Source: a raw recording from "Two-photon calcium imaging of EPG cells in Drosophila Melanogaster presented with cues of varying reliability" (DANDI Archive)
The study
The authors image EPG neurons, the head-direction (compass) cells of the Drosophila central complex, to ask how cue reliability shapes the head-direction signal and how cues are combined and learned.

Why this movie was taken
It is one of many recordings, not chosen for what it shows. A head-fixed adult female (fly 24, 60D05/GCaMP7f) walks on an air-supported ball with a bright stripe in closed loop. Gain is normal until 19.8 s (end of a 200 s block), then inverted: the stripe moves the wrong way when the fly turns. EPG cells express GCaMP7f, brighter with calcium. The protocerebral bridge runs across the frame; each half maps the full circle of directions. Top: two-photon fluorescence, mean of 12 planes, so depth is lost. Bottom: same view, rise above each pixel's 20th percentile in this clip; leftover brain movement also shows there. 183 frames, 0 to 59.46 s, about 0.33 s apart, each averaging 3 volumes; motion-corrected in plane, smoothed, fixed contrast, possibly rotated or mirrored. Scale not recorded; the stripe and fly are not shown. Ball heading (cumulative degrees): 0 at 0 s, 98 at 12 s, 10 at 19.5 s, 46 at 28.5 s, -145 at 33 s, 25 at 39 s, 206 at 49.5 s, 216 at 58.5 s.

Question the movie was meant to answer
How does EPG activity in the bridge relate to the fly's turning before and after the stripe's gain is inverted?

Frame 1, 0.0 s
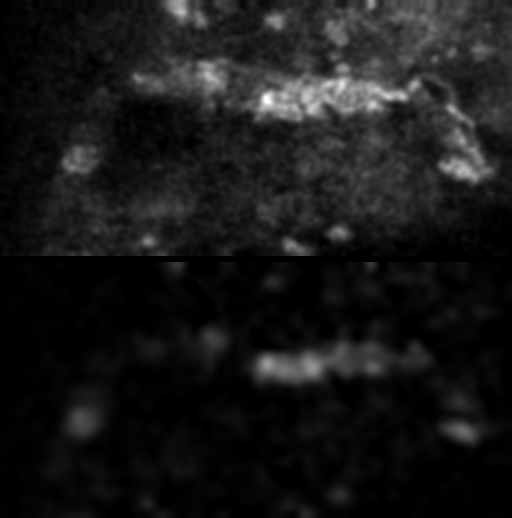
EPG neurons form the fly's compass: each takes input in one wedge of the ellipsoid body, a ring outside this view, and sends an axon to one glomerulus of the protocerebral bridge, the arch whose two arms bend down at the sides here. From other work, recurrent excitation and broad inhibition, including Delta7 neurons in the bridge, confine activity to one bump on the ring, which appears as one copy per half of the bridge. PEN neurons shift the bump as the fly turns, while visual ring neurons anchor it through plastic inhibitory synapses. Inverting the gain will set these self-motion and visual cues against each other.

For now they should agree, because the gain is still normal. GCaMP7f reports raised calcium in a stretch running from near the midline into one half, strongest at its medial end, and in both lateral tips; the other half has only a weak patch near the middle. Because each half maps a full circle, its medial and lateral ends represent neighbouring directions, so this is probably a bump near the wrap-around point. The uneven halves may reflect labelling or tissue depth as much as activity. One frame cannot show how the bump follows turning.

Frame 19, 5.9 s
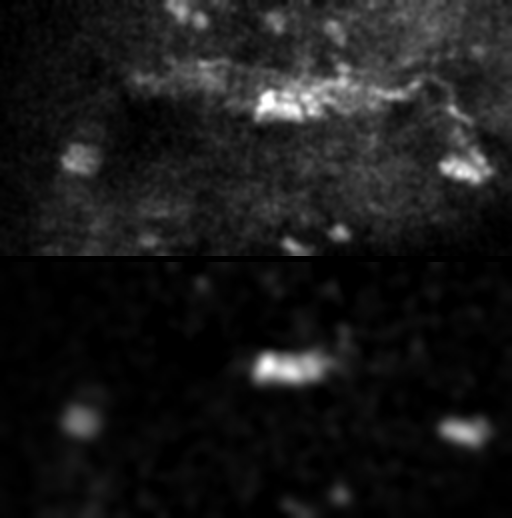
The compass concentrates its activity into a narrower, stronger bump near one direction, with one small lean and return. Calcium rises in the EPG terminals near the midline, while weaker activity along the middle of each arm fades. In one arm a patch flickers until about 2.6 s and is gone by 4.2 s. This loss takes longer than GCaMP7f's own decay would require, so firing there probably wound down gradually. A likely cause is stronger drive to the winning EPG cells, from walking or the stripe, which recruits broad inhibition onto the rest; the frames cannot separate these.

The medial cluster lies about midway between the tips, so it probably includes innermost glomeruli of both halves rather than one, as I first suggested. With both tips active, that still fits one bump at the wrap-around point. The tips do not stay equally active: from about 3 to 5.2 s the cluster's peak leans into one arm as that arm's own tip fades, and by 5.9 s the tip has recovered and the peak has swung back.

Ball heading rises smoothly from 0 to 40 degrees by 6 s, with no reversal at 1.5 s sampling, so this lean and return is not explained by net turning. At the scale of about one glomerulus, the bump is not yet tracking the ball tightly.

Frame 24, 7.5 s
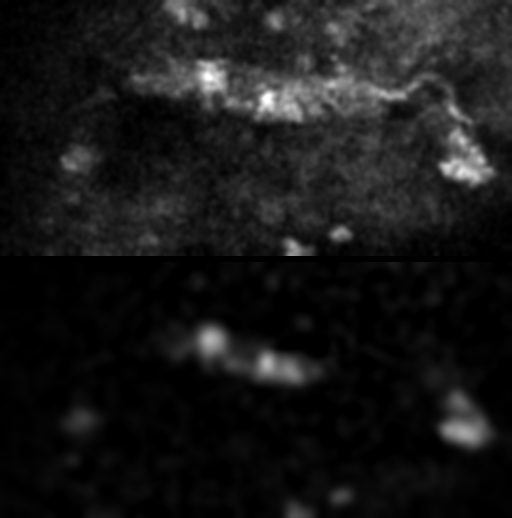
The compass bump starts to rotate. EPG terminals partway along one arm gain calcium from about 6.5 s and, after a slight dip, brighten by 7.5 s, while the midline cluster weakens, most of all on its side facing the other arm. At the two tips, the arm with the new patch loses calcium, while in the other arm activity spreads from the tip back toward the midline. Both copies are therefore moving in the same direction along the bridge, as expected when one bump turns on the ring, and this strengthens the wrap-around reading.

The handover is incomplete: old and new glomeruli are active together. Lingering GCaMP7f signal and frame averaging may exaggerate that overlap.

Ball heading is rising, but slowly, from 40 degrees at 6 s to 48 at 7.5 s, while the bump shifts by about one glomerulus, roughly 45 degrees. The current turn alone is therefore too small. Over the whole 7.5 s the heading change and the bump's net shift are similar, so the compass is probably catching up with a turn it had followed late. PEN input and the stripe, still at normal gain, should both have been pushing this way; what released the jump is not visible.

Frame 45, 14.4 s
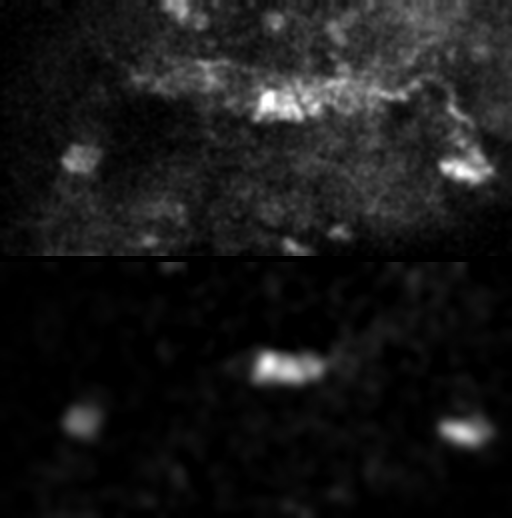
The compass bump keeps drifting the way it set out until about 10.5 to 12 s, becomes weak and broad, then swings back to the wrap-around point. EPG terminals partway along one arm brighten as the midline cluster and that arm's tip fade, and by about 10 s faint activity spreads along the other arm. Heading rises from 48 to 98 degrees between 7.5 and 12 s, so this weaker, less sharply confined bump does not come from a fly that has stopped turning, and it appears while stripe and self-motion still agree.

From about 12 s the return is quicker. The opposite arm's tip brightens first and the mid-arm patch fades, nearly gone by 13 s. By 14.4 s the midline cluster has regained its side facing the other arm, the dimmer tip has recovered, and activity in the opposite arm has retracted to its tip. Both copies thus reverse together, which argues against brain movement.

Ball heading turns back at the same time but only slightly at first, 98 degrees at 12 s and 92 at 13.5 s, when the bump is already most of the way back. The reversal has the direction expected from PEN neurons and the still-congruent stripe, yet the bump runs ahead of the turn, so the ring's own dynamics probably contribute.

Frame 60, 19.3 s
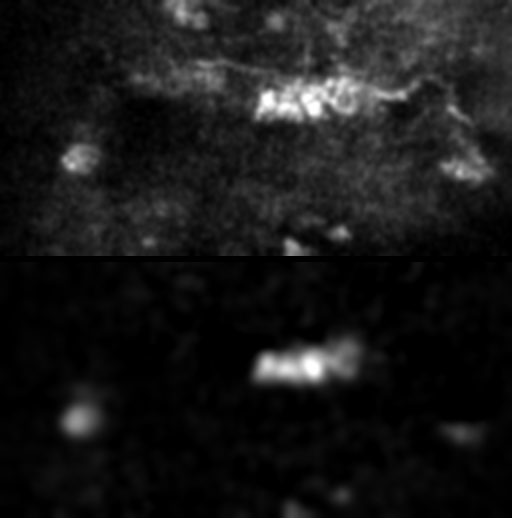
The compass mostly holds its direction near the wrap-around point for nearly four seconds, then rotates again just before the gain switch. Until about 18 s, EPG terminals at the midline and both tips stay active, so recurrent excitation and inhibition probably maintain the bump. One interruption comes at 17.3 s, when the mid-arm patch of one arm lights for a single frame as the cluster's far side and the near tip dip; too brief to count as a move. From about 18.3 s, calcium appears in the glomerulus flanking the midline cluster in the other arm, while that arm's lateral tip fades. By 19.3 s the peak within the cluster has moved toward the newly active glomerulus and the opposite tip is brighter.

Both copies therefore shift in the same direction along the bridge, one dropping its lateral end as it moves outward from the medial end, the other gaining its lateral end. Brain movement would not produce this pairing.

Ball heading falls from 62 degrees at 15 s to 35 at 18 s while the bump holds, then to 10 at 19.5 s as it shifts. A turn signalled through PEN neurons, with the still-congruent stripe, is the likely driver of the shift, while the earlier part of the turn lets heading catch up with a bump that had already returned. This shift cannot reflect the inverted gain, which starts at 19.8 s.

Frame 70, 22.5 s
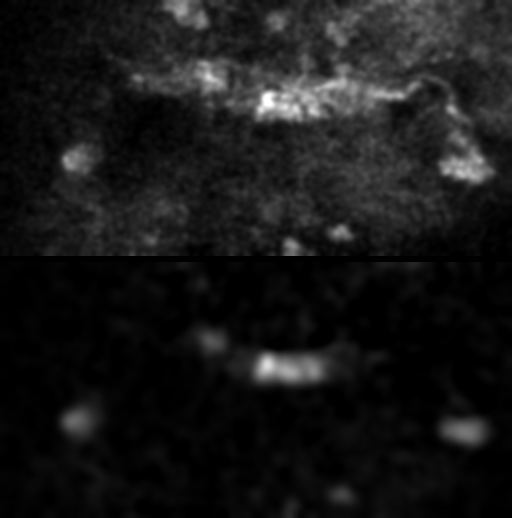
The compass bump reverses, swinging back through the wrap-around point and starting out the other way in the first seconds of inverted gain. In the arm that had just gained a flanking glomerulus, EPG terminals at the lateral tip begin to recover by 19.9 s, while the flank lingers until about 21.9 s and is nearly gone by 22.5 s. The cluster's peak moves toward the opposite arm and dims overall. Partway along that arm, a new patch is faint at 21.6 s and clearer at 22.5 s, while its tip weakens slightly. Both copies thus shift together, slowly and incompletely.

The reversal begins so close to the switch that the new gain need not have caused it. Ball heading rises from 10 degrees at 19.5 s to 26 at 21 s and is still 26 at 22.5 s. A turn acting through PEN neurons should now conflict with the stripe, and the bump moves the way it did with rising heading at 7.5 s, which tentatively favours self-motion. The evidence is thin: the turn is only 16 degrees, and part of the shift comes while net heading is flat.

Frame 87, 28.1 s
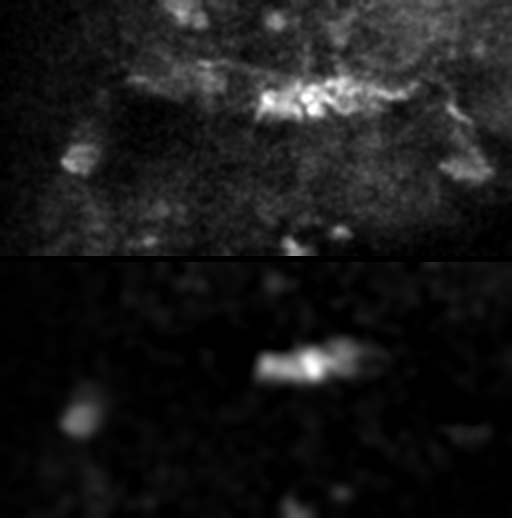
The compass bump stays on its brief excursion until about 24.5 s, then turns back and wobbles by about one glomerulus. EPG terminals in the mid-arm patch fade by about 24.8 s. By 25.5 s the opposite arm's lateral tip has lost most of its calcium, and a faint flank appears beside the midline cluster in that same arm. At 27.1 s that tip is bright again and the cluster's peak has swung back, but by 28.1 s the tip is dim, the flank is clear and the peak lies next to it. The far tip stays active. This repeated pairing of lost tip and gained flank fits a bump moving to and fro.

Ball heading rises from 26 to 52 degrees between 22.5 and 24 s, then stays at 46 to 50 degrees from 25.5 to 28.5 s. Net turning therefore does not explain the wobble, although turns shorter than the 1.5 s sampling could. The bump may instead be shifting between a position favoured by PEN self-motion input and one favoured by the stripe, which inversion has pulled apart. It ends close to its 19.3 s position although heading is about 36 degrees higher. That weakens my earlier tentative preference for self-motion, but a shift this small does not show that the stripe has won.

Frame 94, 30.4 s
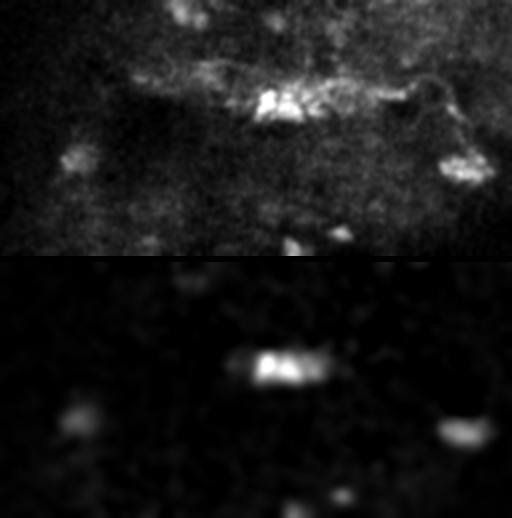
The compass bump holds its displaced position for about 1.6 s, then rotates back within roughly 0.7 s. Until 29.7 s, EPG terminals in the flanking glomerulus stay active and that arm's lateral tip stays dim. By 30.1 s the tip brightens and the cluster's peak moves toward the opposite arm. By 30.4 s the flank has nearly gone, the opposite tip has dimmed, and a faint new flank appears beside the cluster in the opposite arm. Both copies again move together, and the flank's rapid loss suggests that inhibition shut those cells off as the bump left.

A turn is under way: ball heading falls from 46 degrees at 28.5 s to -3 at 30 s. For most of that fall the bump stays put, then it moves. At normal gain, this bump direction went with rising heading (7.5 s) and the opposite with falling heading (19.3 s). The bump is therefore moving with the inverted stripe and against PEN self-motion input. That favours the visual cue, though one small shift that starts late in the turn is weak evidence.

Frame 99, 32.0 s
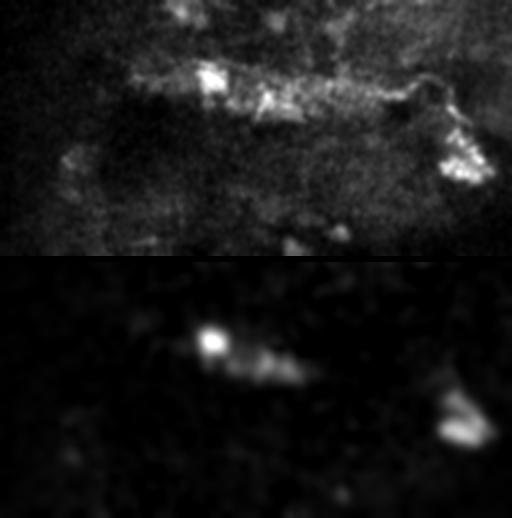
The compass bump keeps rotating the way it started at 30.4 s, first creeping and then leaping. Until 31.7 s, EPG terminals at the midline slowly dim as the new flank strengthens modestly. That arm's lateral tip fades, while the opposite tip brightens and, by 31.7 s, begins spreading back toward the midline. By 32.0 s, one frame later, a glomerulus farther along the flank's arm goes from near baseline to the strongest signal in the bridge. The midline cluster drops sharply, the near tip is almost silent, and the opposite tip's spread is clear. The residual midline signal is probably partly GCaMP7f decay.

Ball heading falls throughout: -3 degrees at 30 s, -48 at 31.5 s, and faster after that toward -145 at 33 s. The creep and the leap thus match a turn that speeds up from about 30 to 65 degrees per second, with inhibition quieting the trailing cells. Yet this bump direction accompanied rising heading at normal gain. That strengthens the case that the inverted stripe is overriding PEN self-motion input.

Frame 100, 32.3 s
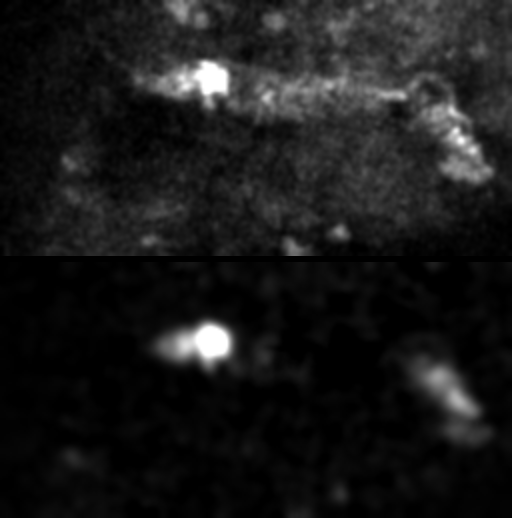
The compass bump keeps rotating fast in the same direction and has now left the wrap-around point. In a third of a second, EPG terminals in the midline cluster fall almost to baseline. The glomerulus that leapt up at 32.0 s brightens further, and activity spreads from it to its lateral neighbour. In the opposite arm, the outermost tip dims as the peak moves inward toward the midline. With the midline and near tip quiet, each half now carries one distinct copy, as expected for a single bump away from the wrap-around point.

The midline loses about four fifths of its signal in this step, a steeper drop than in the step before. The residue at 32.0 s was therefore probably some continued firing as well as indicator decay, with Delta7 and other inhibition now silencing the trailing cells. The stronger leading peak may reflect extra drive during a fast turn; in other work, EPG bump intensity in the bridge rises with turning speed (PMC5440168).

Ball heading is dropping at about 65 degrees per second between 31.5 and 33 s, so the bump is moving at speed with the inverted stripe and against PEN self-motion input.

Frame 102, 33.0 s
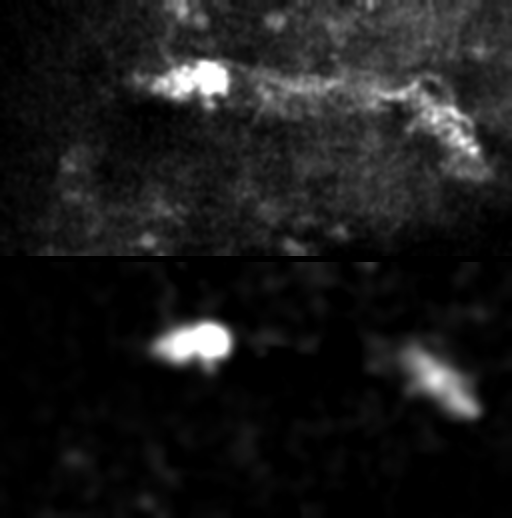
The compass bump keeps rotating in the same direction, but its advance slows and it broadens. In the arm that leads away from the midline, EPG terminals in the neighbour lateral to the strongest glomerulus rise steeply by 32.7 s and only a little more by 33.0 s. In the opposite arm, the outermost tip falls to baseline by 32.7 s while activity extends inward toward the midline. The trailing glomeruli have not yet let go, so several neighbouring EPG cells are active together. Recurrent excitation may be sustaining them, with lingering GCaMP7f signal adding to the overlap; display saturation hides any small decline at the peak.

Heading falls without a break from 46 degrees at 28.5 s to -145 at 33 s. Since the bump began to move at 29.7 s it has rotated about 150 degrees, counting eight glomeruli as a full circle, while heading fell by a similar amount, and in the direction that went with rising heading at normal gain. Matching size with reversed sign is what an inverted stripe overriding PEN input would give, though the comparison rests on few normal-gain turns.

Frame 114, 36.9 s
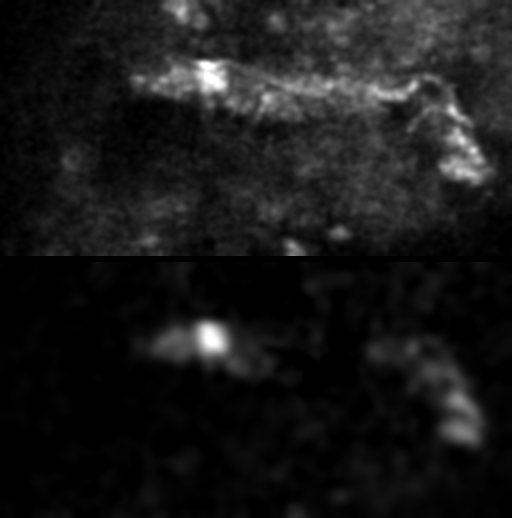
The compass bump holds its direction away from the wrap-around point for about three seconds, then abruptly starts rotating back. Until 36.3 s, two neighbouring groups of EPG terminals in one arm stay strongly active, probably sustained by recurrent excitation; in the other arm calcium declines, draws slightly inward from the tip by about 35 s, and partly recovers on its outer side by 36.3 s. By 36.9 s the lateral neighbour in the first arm has collapsed, the remaining peak is smaller, and weak activity appears on its midline side. In the opposite arm, activity weakens inward and reappears at the outermost tip. Both copies thus shift together, and the dim, spread signal probably mixes decaying and newly recruited glomeruli.

The hold first fits a fly that is not turning: ball heading is -145 degrees at 33 s and -141 at 34.5 s. Heading then rises to -90 by 36 s with the bump still in place, so the compass follows this turn late before it moves. At normal gain this bump direction went with falling heading, so the bump again follows the inverted stripe over PEN self-motion input, now for the opposite turn.

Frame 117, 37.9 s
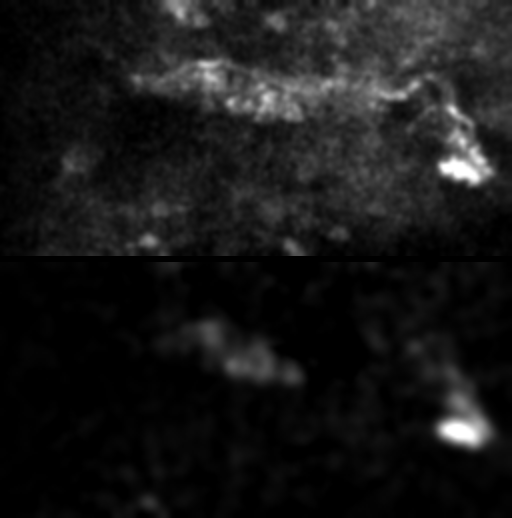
The compass bump keeps rotating back toward the wrap-around point, now gradually rather than in a leap. In the arm where it had rested, EPG terminals at the former peak dim steadily over the second, while the patch on their midline side strengthens; by 37.9 s activity reaches one glomerulus farther toward the midline. In the opposite arm, the inner glomeruli fade as calcium climbs frame by frame at the outermost tip, now the strongest signal in the bridge. This matched shift is one bump moving, with visual drive probably recruiting the leading cells and inhibition releasing the trailing ones; GCaMP7f decay probably stretches the tail.

The two copies look unequal, one compact and bright, the other dim and spread over several glomeruli. Labelling or depth could cause this, so it need not mean the halves disagree.

Ball heading climbs from -90 degrees at 36 s to -25 at 37.5 s, about 43 degrees per second. The bump's direction is the one that went with falling heading at normal gain, so it still fits the inverted stripe rather than PEN self-motion input.

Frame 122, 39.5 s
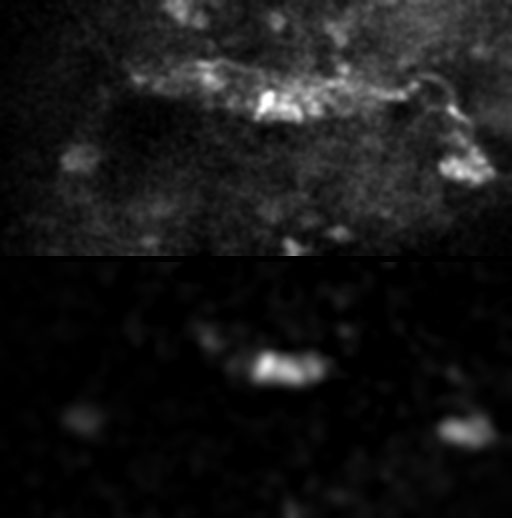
The compass bump completes its return to the wrap-around point, by smooth steps rather than a leap. EPG terminals in the midline cluster brighten from 38.2 s, and by 39.5 s the active stretch extends toward the other arm, while the old patch farther out fades to a trace. The tip that was the strongest signal stays bright until 38.6 s, then dims as activity inward of it disappears. The opposite tip recovers weakly. Calcium at the midline and both tips again fits one bump straddling the wrap-around, with inhibition probably silencing the trailing cells.

Heading rose 170 degrees between 33 and 39 s, while the bump made a net rotation in the direction that went with falling heading at normal gain. Two large, opposite turns have now moved the bump with the inverted stripe, which strengthens the case for visual control over PEN input. The bump has not come back exactly to its 28.5 s position: it lacks the flank it had then, and lies just under one glomerulus to the other side. Heading is 25 degrees against 46 then. The inverted stripe predicts an offset in this direction and self-motion the opposite one, though a shift this small is weak support.

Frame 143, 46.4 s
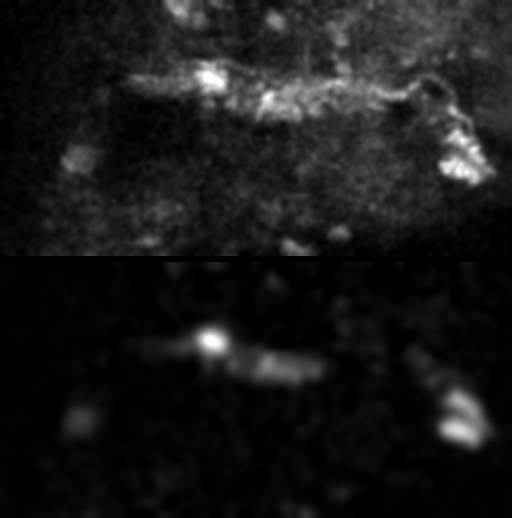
The compass bump holds near the wrap-around point for about six seconds, then rotates away again. Until 45.7 s, EPG terminals at the midline and both tips stay active, so the network probably sustains a steady direction, with one brief lean toward the mid-arm patch at 42.5 s. From about 44 s the cluster dims, a faint flank appears on the side of the brighter tip, and that tip weakens, suggesting a slight drift. The bump then goes the other way: at 46.1 s the mid-arm patch in the opposite arm appears, by 46.4 s it is the bridge's strongest signal, and activity in the brighter-tip arm recovers and spreads toward the midline. Remaining midline calcium probably combines incomplete handover with GCaMP7f decay.

During the hold, ball heading creeps from 9 degrees at 40.5 s to 61 at 45 s, so the bump follows neither cue fully; its slight late drift is in the stripe's direction. Heading then jumps 75 degrees to 136 at 46.5 s, and the bump rotates as it did at 32 s, which accompanied falling heading under inverted gain. It now goes with rising heading, so it moves with PEN self-motion input and against the stripe. That breaks the pattern of visual control in the previous two turns.

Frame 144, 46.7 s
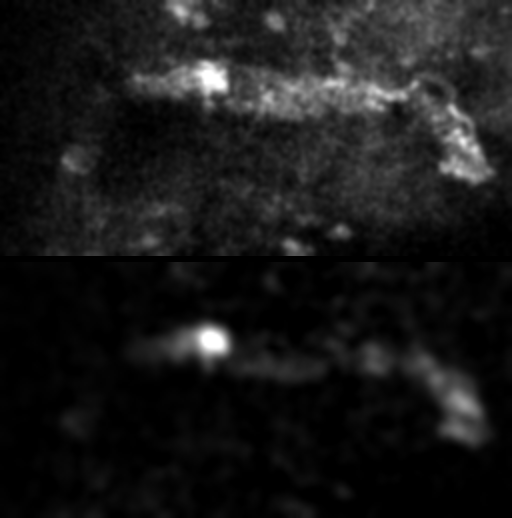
The compass bump continues in the direction it took at 46.4 s and largely leaves the wrap-around point. Within one frame, EPG terminals in the midline cluster lose most of their calcium and the near tip fades almost to baseline. In that arm the mid-arm glomerulus stays the bridge's strongest signal while its lateral neighbour rises. In the opposite arm the outermost tip dims sharply, the peak moves just inward of it, and weaker activity now reaches through several glomeruli toward the midline.

The midline's rapid drop suggests that inhibition has quieted most of those cells. The long, dim stretch in the opposite arm could be a bump sweeping across several glomeruli within the averaging time, plus GCaMP7f decay behind it, or a weakly confined bump; one frame cannot tell them apart.

This resembles 32.3 s, but heading then fell and here it has just risen from 61 degrees at 45 s to 136 at 46.5 s. The bump is therefore moving with PEN self-motion input and against the inverted stripe.

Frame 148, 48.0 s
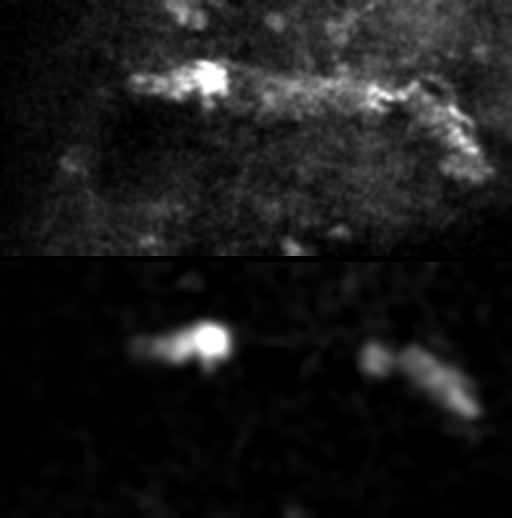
The compass bump has not finished leaving the wrap-around point: it stalls, slips back slightly, then completes the move in one step. At 47.0 s the bump is still broad, with weak calcium along much of the opposite arm; at 47.4 s EPG terminals around the midline regain some calcium as the mid-arm peak dims slightly, and both lateral tips recover a little, the wrap-around pattern again. From 47.7 s this reverses. By 48.0 s the mid-arm peak and its lateral neighbour strengthen sharply, the midline is silent, and the opposite arm loses its outermost tip while its inner glomeruli brighten.

The dim, long stretch lasted about a second, so a weakly confined bump explains it better than a fast sweep. Conflicting PEN and stripe inputs could flatten the bump until one prevails and inhibition sharpens it, but a similarly broad state appeared near 10 s, before any conflict.

Ball heading gains only 19 degrees between 46.5 and 48 s, after 75 in the previous 1.5 s, so the stall fits a turn that nearly paused. A brief back-turn within the sampling gap could explain the slip at 47.4 s.

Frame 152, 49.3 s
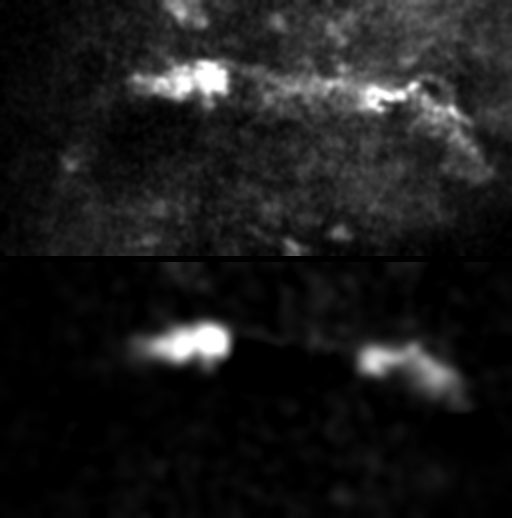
The compass bump finishes its rotation away from the wrap-around point, quickly at first and then settling into a broad state. By 48.7 s the EPG terminals at the outer end of the active stretch in one arm lose most of their calcium, its tip being already silent, and the innermost active glomerulus there brightens until 48.7 s, then levels off. In the other arm the strongest glomerulus holds while its lateral neighbour catches up by 49.3 s. Glomeruli in the middle of the first arm's stretch gain somewhat from 49.0 s, so recurrent excitation probably sustains several neighbouring cells rather than driving further rotation.

Ball heading rises again as this happens, from 155 degrees at 48 s to 206 at 49.5 s. Since 45 s the bump's advance, stall and second advance have matched the turn's fast, slow and fast parts, always in the direction linked to rising heading at normal gain. This episode favours PEN self-motion input, unlike the two turns between 28.5 and 39 s, so neither cue appears to control the bump consistently. Competition or changing visual synapses could explain this. Because the turn since 39 s totals about 180 degrees, the stripe would lead to nearly the same end position by the other route.

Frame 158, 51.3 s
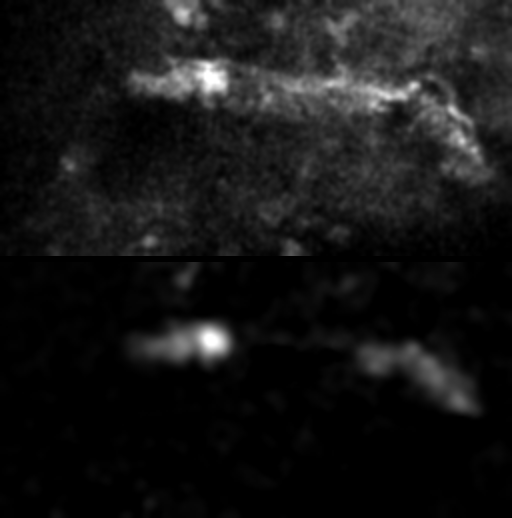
The compass bump weakens over about two seconds, with at most a slight slip back toward the wrap-around point. In the arm with the strongest signal, EPG terminals in the lateral neighbour fade more than the peak glomerulus, which itself dims by 51.3 s. In the opposite arm the innermost active glomerulus loses most of its earlier brightness, while weak calcium reaches farther out from about 50 s, to the glomerulus just inside the tip; the tip stays silent. Both copies lean the same way as they fade, so this may be a small rotation added to a loss of drive.

The decline is slow for GCaMP7f decay, so firing probably wound down gradually. Cell bodies and neuropil outside the bridge also change brightness at about 50.3 s, so a slight axial brain movement may exaggerate the fading. In other work, EPG bump intensity in the bridge rises with turning speed (PMC5440168), and here the fly has just stopped turning: ball heading is 206 degrees at 49.5 s and 208 at 51 s. Conflict between PEN and stripe inputs is a weaker explanation, since without turning they barely conflict. The shift is too small to favour either cue.

